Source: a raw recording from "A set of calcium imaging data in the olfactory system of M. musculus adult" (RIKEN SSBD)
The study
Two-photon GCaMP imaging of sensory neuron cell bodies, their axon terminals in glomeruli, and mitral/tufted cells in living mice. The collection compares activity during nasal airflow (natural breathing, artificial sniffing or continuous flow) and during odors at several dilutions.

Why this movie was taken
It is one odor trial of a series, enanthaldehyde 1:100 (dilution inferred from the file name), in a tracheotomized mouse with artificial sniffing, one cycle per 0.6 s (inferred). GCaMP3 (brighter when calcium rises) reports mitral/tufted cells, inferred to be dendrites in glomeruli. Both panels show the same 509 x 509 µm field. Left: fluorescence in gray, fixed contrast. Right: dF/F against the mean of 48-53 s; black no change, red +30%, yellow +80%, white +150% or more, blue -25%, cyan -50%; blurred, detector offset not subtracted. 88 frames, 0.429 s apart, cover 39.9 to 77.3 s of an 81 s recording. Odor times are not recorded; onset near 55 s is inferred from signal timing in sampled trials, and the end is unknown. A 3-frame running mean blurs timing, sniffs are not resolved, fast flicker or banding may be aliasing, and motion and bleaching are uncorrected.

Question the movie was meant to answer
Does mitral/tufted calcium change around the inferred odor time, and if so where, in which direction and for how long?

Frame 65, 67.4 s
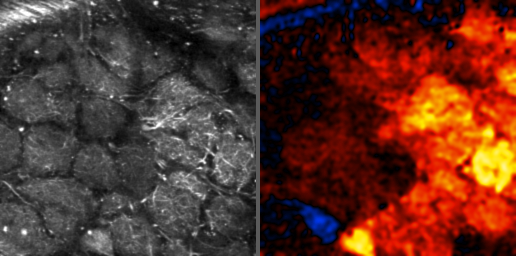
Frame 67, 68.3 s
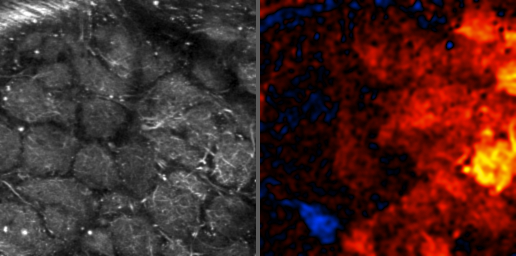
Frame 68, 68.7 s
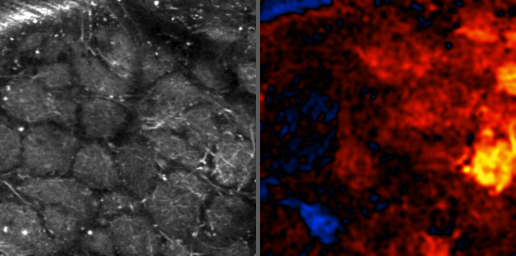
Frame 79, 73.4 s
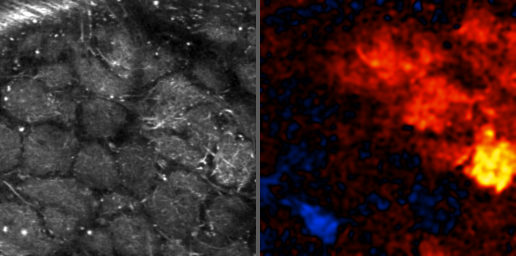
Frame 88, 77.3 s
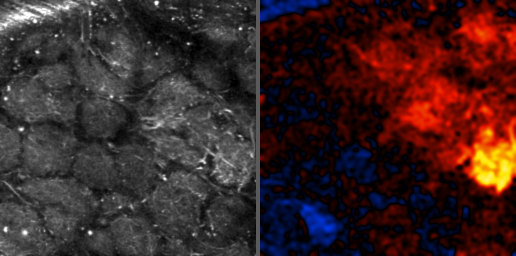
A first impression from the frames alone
One glomerulus keeps most of its calcium through the shared collapse and then climbs again. Seen: between 67.4 and 68.7 s most active glomeruli empty, but this one only falls from about 85% to 65-70%, regains about 80% by 73.4 s and is still near 75% at 77.3 s. Indicator kinetics should be similar in its neighbours, so they do not explain the difference. Inference: a high-affinity receptor detects residual odor, or the tufts enter a self-sustained state. The dip followed by recovery suggests that one drive was lost and another remained.

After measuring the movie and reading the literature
One glomerulus stays lit after odor drive falls
In two of two trials in one mouse, one odor-driven glomerulus of the olfactory bulb kept at least three quarters of its calcium signal for about nine seconds after most of its neighbours switched off together; what keeps it active was not tested.

The cause of this persistence is untested: odor concentration, valve times and sensory terminals were not recorded, and no blank or dilution movie was available. What is seen is one glomerulus in one field, in 2 of 2 trials.

That glomerulus, at the right edge of a mitral/tufted field, answers enanthaldehyde strongly and does not switch off with the others. Between about 67 and 69 s the bottom glomerulus loses about 90% of its signal and the lower-right one 76%; this one loses 25% (main) and 18% (replicate). It ends the movies at 59% and 54% of peak, while 17 other hand-placed regions end at 28% or less. Palette decoding agrees with the first reader. Drift is below a pixel and nothing is clipped.

The recovery needs narrowing. It is 18 points in the main trial and 11 in the replicate, where it is gone by the end. The central neighbour rises 15-16 points in both trials, so recovery is not private to this glomerulus.

The reader offered residual odor or a self-sustained state. A partial test is possible. Sniffs of 0.6 s would fold to a ripple near 0.66 Hz, and such a ripple appears with odor. In the persistent glomerulus it survives at about a third of its size, roughly three to four times what brightness predicts, near its odor phase (-0.06, -0.33 rad). The central and upper-left neighbours shift by 2.1-2.5 rad, back close to their pre-odor phase. Against a simple reading, two other regions keep their odor phase without staying bright, absolute shifts depend on the exact rhythm, and a row-wise test of folding gave the right sign but twice the expected slope.

Processing could not easily make this. The three-frame mean weakens the ripple but treats all regions alike and does not change phase differences between them; it cannot create a high level in one glomerulus. Folding is why the ripple is slow. The excerpt ends at 77.3 s, so the final decay is unseen. Display scaling affects percentages, not the contrast between glomeruli.

I infer continued sniff-by-sniff drive, probably residual odor, at about 55%, and circuit persistence at about 33%. The nearest paper opened, PMC13066794, shows seconds-long, mostly inverted post-odor patterns in mouse glomeruli. A strongly driven glomerulus that stays on is a new example of that kind. The source paper could not be found or read.

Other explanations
(1) Circuit persistence or rebound in the tufts, with breathing only modulating it, about 33%. For: partial recovery without known new stimulus, shared with C; post-odor activity is known in mouse glomeruli; UR and M show that kept phase does not require a high level. Against: ripple in P stays near odor phase rather than its own weak pre-odor phase.

(2) Slow calcium clearance special to P, about 5%. For: high level. Against: passive decay cannot rise.

(3) Motion, focus or edge artefact, about 3%. Against: sub-pixel drift, stable texture, both trials.

(4) Odor valve or line clearing slowly is a form of the best explanation and cannot be separated from residual odor in the nose.

Remaining few percent: other causes.

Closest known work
Nearest: PMC13066794 (passages read), two-photon imaging of mitral/tufted dendrites in mouse glomeruli, with activity patterns persisting for seconds or longer after odor as OFF ensembles anticorrelated with ON. Same: output-side glomerular activity outlasting odor. Differs: awake, GCaMP6f, odor timing verified by photoionization detector, inverted pattern. Left as new here: a strongly ON glomerulus staying ON, and a difference in ripple phase between glomeruli, in one field. It cites Patterson 2013 on an odor afterimage (reference list only).
PMC5951802 (passages read): anesthetized Thy1-GCaMP3 glomeruli decline to about 37% of peak over 30 s odor; the passages read report no single glomerulus persisting afterwards.
PMC4585128 (passages read): habituation after prolonged odor, attributed to reduced sensory input; test pulses, not offset persistence.
PMC3578271 (passages read): OFF responses in juxtaglomerular cells.
PMC12044044 (passages read): tufted-to-mitral excitation, bursts about 1.5 s, much shorter.
PMC5890244 (passages read) and PMC9352350 (one passage): nothing on persistence there. PMC5517565: opened, word search gave no match.

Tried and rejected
Row-by-row phase fit to prove that 0.66 Hz is the folded sniff: sign as expected of a folded rhythm, but slope (-0.035, -0.030 rad per row) about twice the prediction, so not proven. A first phase comparison used each window's own start; redone on a common clock. Kept odor phase as a private mark of P: rejected, UR and M share it. Rise as private to P: rejected, C shares it. Rise as lasting: not in the replicate. Detrending order does not change the phase shifts, and ripple phase is coherent across tiles of P (0.98, 0.97). The block bootstrap measures spatial, not trial-to-trial, uncertainty. A further search was refused for quota.

